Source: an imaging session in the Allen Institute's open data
# A few degrees of gaze change how strongly deep cells of mouse visual cortex answer a familiar picture

One excitatory neuron in this recording looks hopelessly unreliable. Shown its favourite picture hundreds of times, it sometimes doubles its fluorescence and more often does nothing. The explanation lies in the eye. With gaze in its best window, about 2° wide, the cell answered 79 of 79 flashes. With gaze some 3° to one side, it answered 0 of 100.

This cell is the extreme case of something common among its neighbours, deep in the primary visual cortex of a running mouse. Part of what looks like noise or slow drift in these cells, and much of the noise they share, is an orderly response to small shifts of gaze. The population nevertheless identifies the picture almost without error. The mouse still misses two changes in three, partly because it responds less late in the hour and partly because it reports some changes far more readily than their reverse.

## The circuit and the experiment

Primary visual cortex receives the retinal image through the thalamus. Each of its neurons responds to a particular arrangement of light and dark in a small part of the visual field, its receptive field. The 144 cells studied here lay 375 µm below the surface, around the top of layer 5, a layer that sends output to other cortical areas and to the midbrain. They were excitatory cells carrying the calcium indicator GCaMP6f, imaged 31 times a second in a 130-day-old female mouse. Responses are given as percentage rises in fluorescence, an indirect measure of firing.

The head-fixed mouse performed the Allen Institute's change-detection task for an hour. One of eight natural pictures flashed for 250 ms every 750 ms, and licking when the picture changed earned water. About 4% of flashes were omitted. The pictures were familiar from 11 earlier sessions. Grey screen came before and after the task, and a short film ended the session.

This mouse ran for 85% of the task, typically at 26 cm/s. It reported 104 of 301 changes and licked on 3 of 44 sham changes. Its hit rate fell from 53% in the first half hour to 20% in the second. It also moved its eyes often, making about 800 saccades with a median size near 6°. Gaze varied mainly horizontally, over a span of roughly 8°. All angles are estimated from the size of the eye, so their absolute scale is approximate.

Some screen light leaked into the microscope, which confirmed stimulus timing to within one imaging frame. Most of it was subtracted along with the glow of the neuropil, the mesh of axons and dendrites around each cell.

## A handful of cells names the picture

Activity was sparse. The median cell produced 1.2 clear calcium transients a minute during the task and 0.2 on a grey screen. A typical transient reached 27% and decayed in about a third of a second, while the largest one in a hundred exceeded 160%. The busiest tenth of the cells produced 42% of all transients. A repeated flash drew a transient from about five cells, or 3% of the population.

Fifty-four cells (38%) responded consistently, by at least 3%, to one or more pictures, and 37 of them to only one. They reached half their peak about 120 ms after picture onset. Four never failed: each answered every one of more than 300 repeats of its best picture seen while running with a steady eye. The population's response to a single flash identified the picture 97% of the time on held-out trials, where chance is about one in eight. The ten strongest cells alone gave 94%.

Many of the remaining cells were simply not being shown what they preferred. The film drove strong, repeatable responses in 27 of the 90 cells that ignored the pictures (30%), and in 15 of the 54 that answered them (28%). Preferences were also spatially intermingled. Cells 20 to 60 µm apart were no more alike in their picture tuning than cells over 200 µm apart. The likely basis is narrow feature selectivity combined with a high firing threshold, so that any eight pictures happen to suit only a scattered minority.

## Gaze strengthens some cells and weakens others

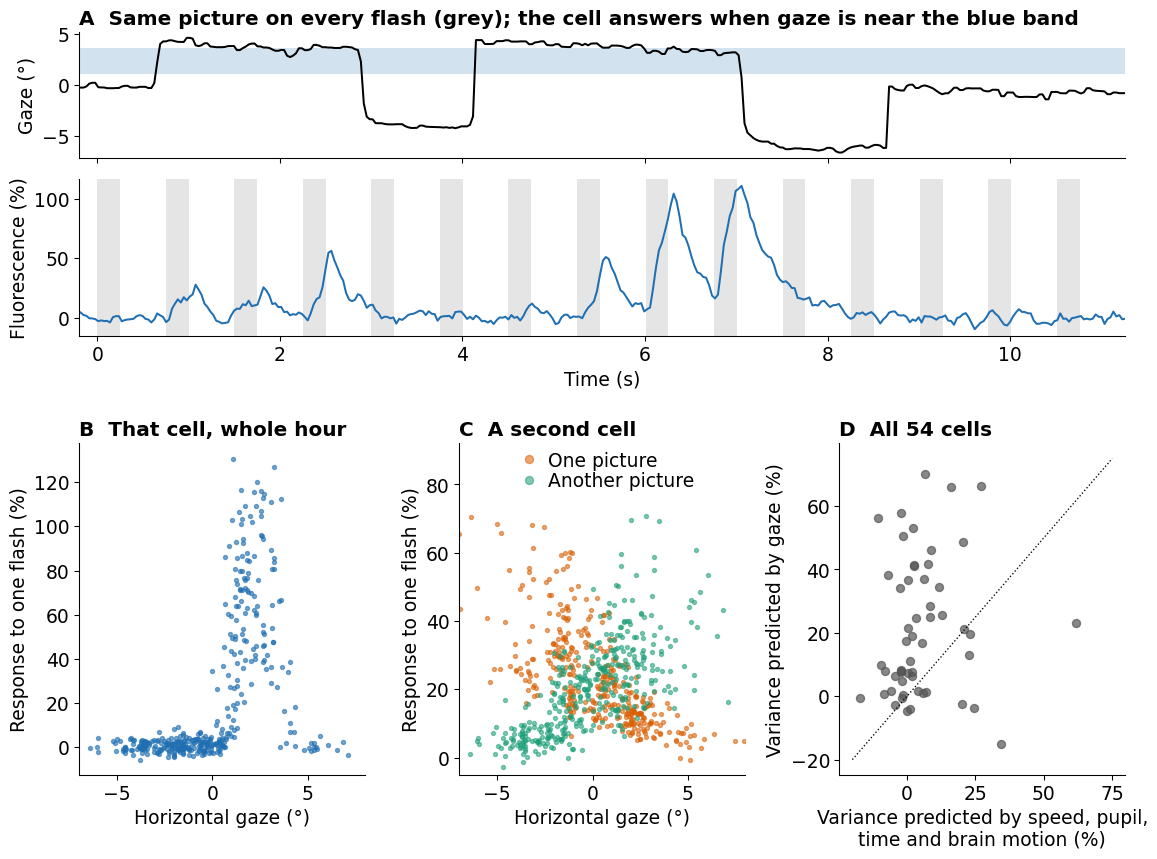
Panel A follows the cell described at the start through 11 seconds of one repeating picture. Its responses grow as the eye drifts into a narrow band, and vanish when a saccade carries the eye away. Over the whole hour (panel B) it responded by 71% on average inside its best window and by 1% just to one side. Beyond the other side it was silent again, on all 13 flashes. Its tuning for gaze was about 2.5° wide at half height.

Gaze significantly affected 42 of the 54 responsive cells. Between their worst and best gaze positions, 36 cells at least doubled their response and 13 raised it fivefold or more. While the mouse ran, gaze predicted a median 17% of the flash-to-flash variance in a cell's response to its best picture, on held-out trials. It predicted more than a quarter in 20 cells and more than half in seven. Running speed, pupil size, elapsed time and brain motion together predicted a median of 2% (panel D). The share due to gaze depends on the measure. It was 8% for the rise above the level just before each flash, and 1% for inferred firing events, which favour large transients (10% in the 18 strongest cells).

Ten of the 20 most sensitive cells had a clear best gaze position, with weaker responses on both sides and a typical tuning width near 4°. The others were strongest toward one end of the range the eye explored. Given the picture, the population's activity revealed horizontal gaze with a median error of 0.7°, against 1.7° for a blind guess.

Three observations point to the retinal image as the cause. First, the effect was immediate. When a saccade fell between two flashes of the same picture, responses moved as each cell's gaze tuning predicted in 52 of 54 cells, and by 92% of the predicted amount. Second, eye movements alone did not drive the cells on a grey screen, though cells so quiet could hide a change in gain. Third, the effect depended on the picture. The cell in panel C preferred gaze to one side for one picture and to the other side for another. Three of the six cells that could be compared across pictures reversed in this way, which a fixed eye-position signal scaling the cell's output could not produce. Nor did all cells move together: 17 clearly grew stronger toward one side and 15 toward the other.

Mouse receptive fields are generally ten degrees or more across, so such sharp tuning may seem surprising. But a field contains narrower light-preferring and dark-preferring zones, and a small shift can move an edge from one to the other. The firing threshold would then sharpen the effect, as would the indicator's bias toward bursts. This mechanism is an inference, because receptive fields were not mapped.

The shifts did not confuse one picture with another. Population patterns on successive flashes correlated at 0.83 with the eye still, 0.62 across a saccade and 0.04 across a real change. The mouse licked on 3%, 4% and 38% of these occasions.

## The eye creates shared noise and some of the drift

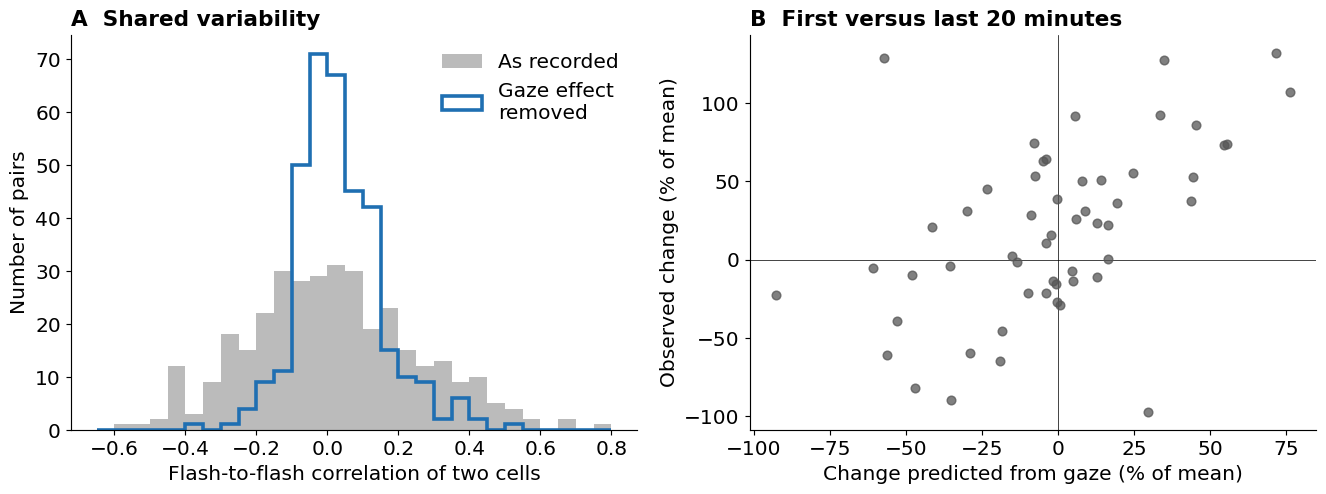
Cells that fluctuate together under a constant stimulus are often assumed to share connections or a common arousal signal. Here, 346 pairings of cells that answered the same picture had a mean correlation of only 0.02, but that average hid strong couplings of both signs. Seventy-three pairs correlated above 0.2 and 61 below −0.2. With the effect of gaze removed, only 30 and 6 remained, and the spread of correlations halved, from 0.24 to 0.12 (panel A). Removing speed, pupil, time and brain motion left it at 0.23. Distance between the cells made no detectable difference.

Two cells that seem to inhibit each other may therefore just want the eye in different places. A preprint on marmoset visual cortex reaches a similar conclusion, attributing nearly all shared variability to fixational eye movements (bioRxiv, 2026, PMC13738441). In this mouse the account is less complete, since some positive coupling survived.

Over the hour the population did not fatigue. Its mean response rose by about 15%, and 44 of 54 cells kept the same best picture. Yet 13 cells changed their response more than twofold between the first and last 20 minutes. Average gaze moved by about 2° in that time. Gaze tuning measured only in the middle 20 minutes predicted which cells would gain or lose (correlation 0.52, panel B), accounting for about a quarter of the variance in those changes.

The rest need not be plasticity either. It correlated with changes in each cell's resting brightness (0.47), and the tissue slid about 30 µm sideways during the session, so a slow change of focus is a plausible contributor. So is arousal, since the pupil's area grew by about 45%.

## Stopping halves the response

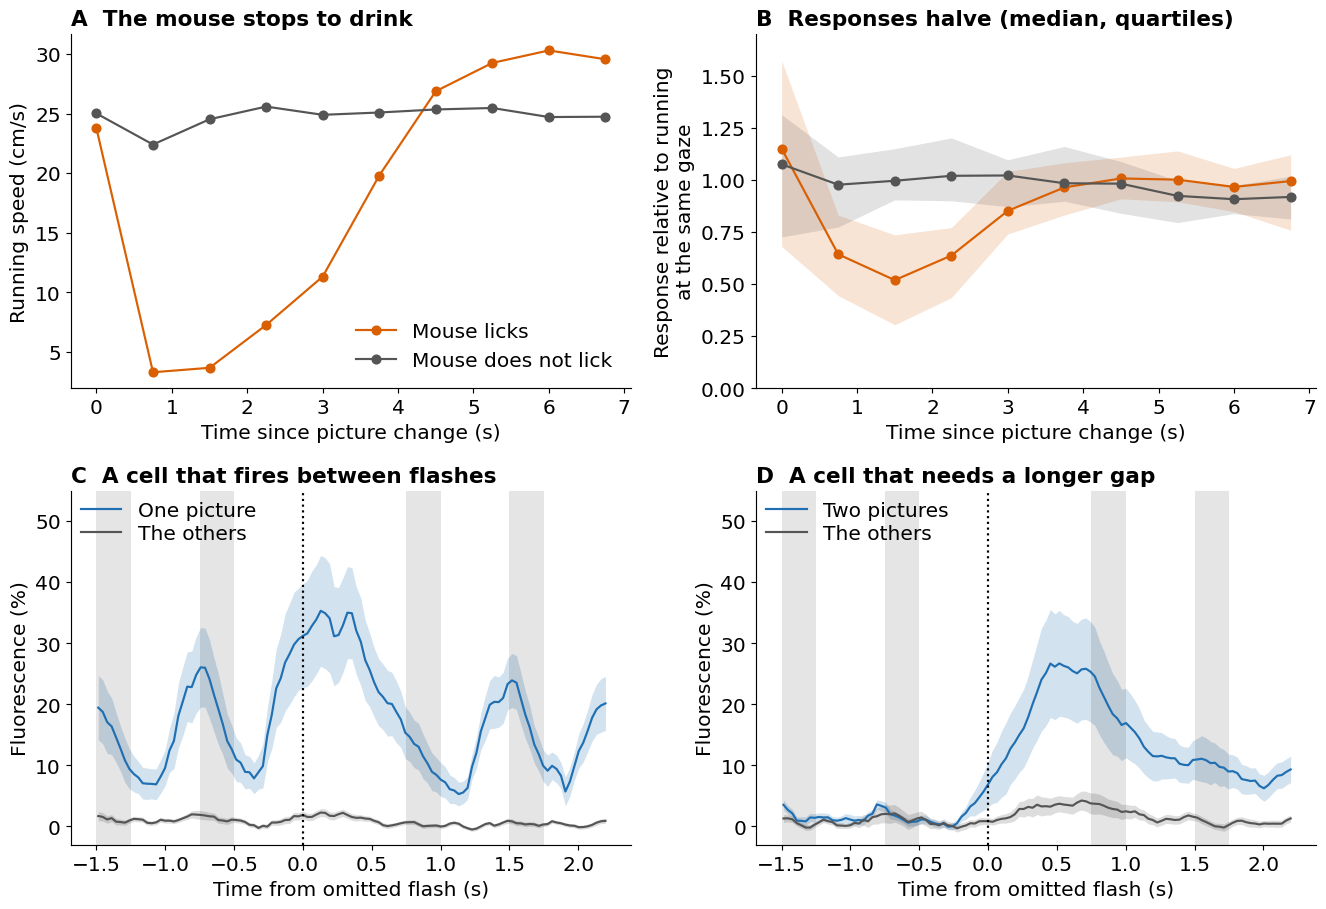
When a change drew a lick, the mouse braked, usually to drink. Within two flashes the median cell's response had fallen to 52% of its running value, and to about 40% after correctly reported changes alone. It recovered by about four seconds, as the mouse sped up again (panels A and B). After changes that drew no lick, the mouse mostly kept running and responses held steady. The dip is therefore not adaptation to the new picture.

Unlike gaze, stopping pushed nearly all cells the same way. At matched gaze, 52 of 54 cells responded less when the mouse was still, 38 of them significantly, and the median response was halved. Picture identification fell from nearly 100% during steady running to 82%. Resting fluorescence changed by less than 1%, which argues against cells slipping out of focus. Pupil area was a poor guide to these brief stops: it had hardly changed when responses first dropped by a third, and it later shrank by only 5 to 10%.

Most stops involved licking, so the two are hard to separate. Licking while running left responses at 96%, whereas standing without licking lowered them to 74%, though only 22 such flashes had comparable gaze. Locomotion is known to raise visual responses in this area. Release from inhibition is the usual proposal, but recordings from inhibitory cells show that the simple version does not hold during visual stimulation (Pakan and colleagues, eLife, 2016; Dipoppa and colleagues, Neuron, 2018). This session measures the size and speed of the effect and leaves its source open.

## Adaptation is quick, and a few cells fill the gaps

With running and gaze accounted for, the first flash of a new picture evoked about 1.5 times the population response to a repeat. Inferred firing events gave a larger ratio, about three. The median cell's response to its best picture gained less, roughly 10 to 20% (first points in panel B above). By the second flash the population ratio was already near 1.1. Five cells went the other way, answering the first flash with only about half their later response.

A pause partly restored the response. The flash after an omission evoked 1.2 to 1.4 times the usual amount, and the mouse licked at 16% of such flashes, against 3% of ordinary repeats. Both observations fit synapses that weaken with use and recover within seconds, a mechanism proposed as the short-term memory behind this task (Hu and colleagues, PLoS Computational Biology, 2021).

The omission itself left population firing at its grey-screen level. Three cells, however, were strongly active then, and their activity depended on which picture had been showing. The cell in panel C began to rise about 170 ms after one particular picture disappeared. Ordinarily the next flash cut it off; when that flash was omitted, the cell climbed further and then faded by half on its own. During omissions it averaged 28% after that picture and about 3% or less after any other. Its gap activity built up fourfold over the first four flashes. The cell in panel D was nearly silent in ordinary gaps, but reached about 30% when the gap after either of two pictures was prolonged.

Such cells could be mistaken for detectors of a violated expectation. Their rise began before the missing flash was due, however, which suggests a slow rebound from picture-specific inhibition or a response to an afterimage. Electrical recordings in this task likewise found cortical firing that ramps through omissions without a break (Science Advances, 2025, PMC12094227). In these few cells, a trace of the last picture survives for about a second.

## The cortex tells the pictures apart, but the mouse ranks them

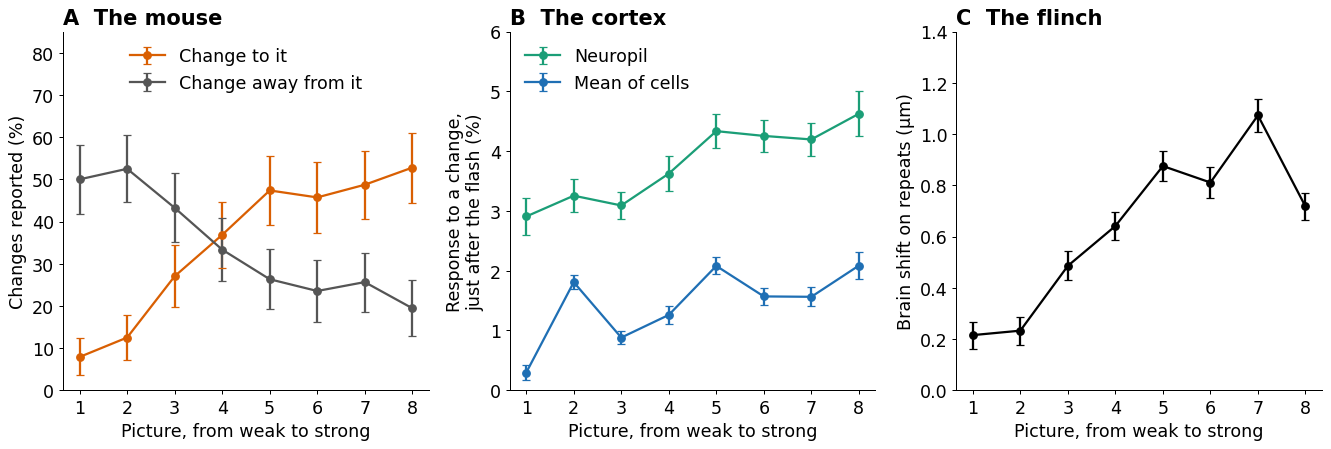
The mouse did not miss changes for lack of information in these cells. They identified the new picture on 99% of hits and 99% of misses. For a given picture, their mean fluorescence response was no larger on hits, although inferred firing was about a fifth higher.

Instead, the mouse behaved as if the pictures lay on one scale from weak to strong, and it licked mainly for steps upward. Pictures that were easy to detect on arrival were those whose departure went unreported (panel A). Across the eight pictures, the two hit rates correlated at −0.98, a value reached in none of 5,000 shuffles. Changes from the three weakest pictures to the other five were reported 47 times in 81, and the reverse changes 9 times in 81. A ranking learned from separate trials still divided upward from downward steps, at 47% against 22%. How different two pictures looked to the recorded cells did not predict detection.

Time in the session predicted misses about as well as the ranking did, perhaps because thirst waned. Upward and downward steps were reported 65% and 39% of the time in the first half hour, but only 29% and 9% in the second.

Asymmetric detection is known in this task, and Hu and colleagues partly reproduced it with depressing synapses. What stands out here is how well one ranking describes it. The ranking matched the neuropil's response to changes, measured just after the flash to avoid leaked screen light (correlation 0.92, and 0.93 on misses alone). The mean of the cells at the same moment leaned the same way, though not significantly (0.64; panel B), as did the neuropil's response to repeats (0.45). The neuropil pools many more neurons, so it may better reflect the total drive that a downstream area receives.

The ranking also showed in the body. Even repeated flashes made the running mouse flinch: the wheel slowed slightly and the brain shifted by about 0.6 µm, peaking 130 ms after picture onset. Omitted flashes produced no such shift. Its size ranged from 0.2 to 1.1 µm across pictures and followed the ranking (0.89; panel C), on flashes with no change and no lick.

A reasonable guess is that the mouse responds to a rise in pooled visual drive and makes little use of which cells are active. That rule would also explain its licks after omissions, and it would be fairly insensitive to gaze shifts, which strengthen some cells while weakening others. The evidence is limited, though. The correlations rest on eight pictures and were the best of about a dozen comparisons, and movement may itself contribute to the neuropil signal. Against a purely local account, the strength of the preceding picture clearly affected the mouse but did not measurably affect the mean response here. The comparison between old and new may be made elsewhere.

## What this session adds

In this one patch of one mouse, the picture determined which few cells could respond, gaze shaped how strongly many of them did, and running scaled nearly all of them together. The code for a familiar picture appears closely tied to its position on the retina. Whether that sensitivity is special to this depth cannot be judged from a single plane. It does mean that a cell which seems noisy, or seems to change its preferences over an hour, may be faithfully reporting a slightly different view.

